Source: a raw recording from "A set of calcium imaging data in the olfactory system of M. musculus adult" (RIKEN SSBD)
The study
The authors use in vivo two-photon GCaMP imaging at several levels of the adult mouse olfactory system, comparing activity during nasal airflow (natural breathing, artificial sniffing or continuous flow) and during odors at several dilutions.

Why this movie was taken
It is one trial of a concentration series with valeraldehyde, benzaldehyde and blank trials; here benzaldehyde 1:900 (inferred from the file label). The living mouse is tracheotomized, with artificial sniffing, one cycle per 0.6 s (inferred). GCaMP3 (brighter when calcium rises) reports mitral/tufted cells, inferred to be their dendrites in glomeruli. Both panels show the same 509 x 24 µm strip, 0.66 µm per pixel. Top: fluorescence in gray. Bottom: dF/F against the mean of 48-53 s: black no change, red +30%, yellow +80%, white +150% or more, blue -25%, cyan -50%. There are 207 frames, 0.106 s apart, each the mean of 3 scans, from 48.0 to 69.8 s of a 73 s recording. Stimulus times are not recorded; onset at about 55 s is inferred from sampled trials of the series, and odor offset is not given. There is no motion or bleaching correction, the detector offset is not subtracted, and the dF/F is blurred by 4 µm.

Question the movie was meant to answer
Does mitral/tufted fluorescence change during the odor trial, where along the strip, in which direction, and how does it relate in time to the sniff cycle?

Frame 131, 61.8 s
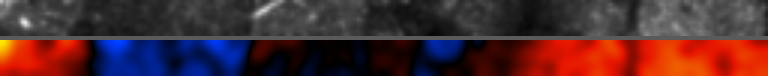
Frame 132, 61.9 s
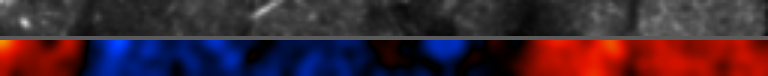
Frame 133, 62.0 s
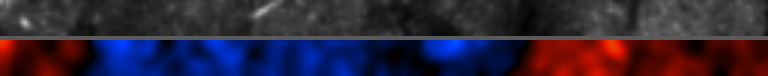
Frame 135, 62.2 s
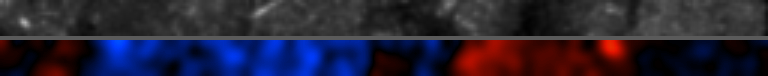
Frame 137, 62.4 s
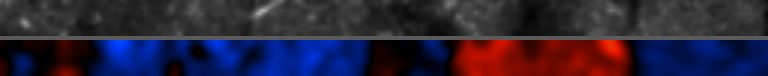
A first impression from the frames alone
Odor reverses the sniff phase of the first responder. Seen: before odor these patches peak almost together every 0.6 s. From about 62.6 to 67 s the first responder peaks when the narrow patch is at its low, while the bright-process glomerulus recovers close to its old phase. Inference: a fixed latency difference or unchanged pump-timed motion cannot give both states. Sniff-timed inhibition of ongoing activity, slow late sensory input, or residual odor washed out by each inhalation could. If real, recent odor history changes when in the sniff a glomerulus reports to the cortex. The beat is only several percent and sampled about six times per cycle.

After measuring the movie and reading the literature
After odor, some glomeruli beat half a sniff off
In one mouse, after a strong odor pulse is inferred to end, some of its smell-processing units keep pulsing with each artificial sniff for seconds but about half a sniff away from their own earlier rhythm, possibly because leftover odor reaches the sensors between inhalations, which was not tested.

What could not be tested comes first: there is no airflow or odor trace, no repeat of any trial, no other sniff period, and all movies come from one mouse. The cause is therefore open. What is seen is firm.

Before odor the first responder, the narrow patch and the bright-process glomerulus brighten together every 0.6 s, within about 0.1 cycle. From 62.6 to 67 s the first responder beats as strongly as before but half a cycle from the narrow patch: -0.49±0.02 cycle, correlation -0.90 against +0.93. The narrow patch has barely moved, so the pump did not slip. Motion is about 0.1 pixel and the reversed zone ends sharply at the glomerular border. Averaging three scans per frame delays every region alike and cannot reverse one.

The first reader's observation is confirmed, but it is not a property of the first responder. Across seven regions and five movies, 26 region-movies had a beat strong enough to score: 7 reverse, 1 is intermediate and 18 keep their phase. In all 7 every one of 8 cycles is more than a quarter cycle off. They are two regions after benzaldehyde 1:900, four after 1:300 and one after valeraldehyde 1:900. None of 10 reverses in the blank or after valeraldehyde 1:2700. The first responder itself reverses after both benzaldehyde doses and not after valeraldehyde.

The simplest account is leftover odor: after offset each inhalation brings clean air, and odor held in mucus or airway reaches receptors between inhalations. One right glomerulus fits well: it flips within one or two sniffs, stays elevated after two of the odors, and its reversed beat fades with the mean (r=0.92-0.99).

Several measurements resist this. Only 2 of 7 reversed regions stay clearly above baseline; five lie at 0.78-1.10 of it. The bright-process glomerulus is driven 2.3-fold by benzaldehyde 1:900 yet keeps its phase. Measured from the phase during odor, the shift is only 0.29-0.44 cycle. The reversed beat rises faster than it falls, more like a late pulse than a washout dip. The apparent dose dissociation of the right glomerulus rests on a beat too weak to score after valeraldehyde 1:2700. Backflow from the airway, or inhibition and adaptation left by the odor, remain possible.

The probable source paper could not be read. The nearest paper opened, PMC6597857, reports suppression by clean-air inhalation and proposes removal of intranasal odor, but I found no post-odor phase reversal in the passages read. Imaging sensory axons with airflow recorded would decide: residual odor predicts the same reversal in the nerve input.

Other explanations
1. Circuit or receptor change from odor history (sniff-locked inhibition, adapted sensory neurons; about 0.2). For: 5 of 7 reversed regions lie at or below about 1.1x baseline. Against: fast-rising pulses from the floor rather than dips; does not by itself explain R1 staying elevated.
2. Backflow of odor from nasopharynx or tracheal tubing when suction stops (about 0.17). For: fast-rise pulse, similar late phase across regions and both odors. Needs the airflow trace.
3. Delayed drive by odor converted by nasal enzymes (about 0.06). For: both odors are aldehydes; delayed metabolite-driven responses are reported in PMC13684750. Against: printed delays are about 50-200 ms; the late phase is not seen during odor.
4. Concentration-dependent latency (about 0.05). Against: R1 phase is flat while its signal decays.
5. Motion, scatter, pump slip, display (about 0.02). Against: motion about 0.1 px, NP as internal clock, sharp borders, absent in blank. Scatter or mixing may explain the intermediate BP shift.

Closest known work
PMC6597857 (passages read) is nearest: mouse mitral/tufted GCaMP6f imaging with artificial inhalation at 0.25 Hz. Some cells are suppressed by inhaling clean air; the authors suggest intranasal odor is transiently removed by each inhalation, and they note small post-odor transients from incomplete clearance. Same: washout idea, clean-air suppressive phase. Left as new: a phase reversal within the same glomerulus after odor, beside a neighbour that keeps phase, seen after some odors and doses only.
PMC13684750 (passages read): metabolite-driven glomerular responses delayed by about 50-200 ms, kept in mitral/tufted output; about the odor period.
PMC7378796 (passages read): baseline sniff-locking, mitral phase advance during odor; no post-odor reversal in passages read.
PMC5179112 (passages read): respiration gates sensory drive of mitral/tufted cells; circuit rival.
PMC5719977 (passages read): odor-history dependence of mitral responses; no sniff phase.
PMC3578271 (passages read): OFF responses in juxtaglomerular cells; no phase reversal.
PMC3626767, PMC4208450 (passages read): retronasal maps; the first suggests exhalation timing could mark retronasal odor, not measured.
PMC3610170, PMC3027679 (passages read): sniff-linked responses and flow rate; no reversal found.

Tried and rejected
Pump slip: NP keeps its phase within 0.12 cycle in all five movies. Motion about 0.1 px. Repeated frames: none. Processing: each frame averages 3 scans and the gray panel is smoothed and gamma-compressed; this can blunt a beat and add the same small delay everywhere, but cannot reverse one region beside another, and 0.106 s frames do not alias 1.67 Hz. dF/F colors were not used. The excerpt (48-69.8 s) hides whether FR returns to its old phase. Uniqueness of the first responder: rejected, L, R1 and R2 also reverse. Strong drive as sufficient cause: not supported (BP at Bz900, L at Va2700 keep phase). Not counted because too weak or variable (9 of 35): L in Va900 and Bz900, R2 in four movies, R1 in Va2700, tri in blank and Va900; several of these point to the reversed side (L +0.44, +0.37; R2 +0.34) but cannot be relied on. Not possible here: repeat trials, airflow, other sniff periods, sensory axons.

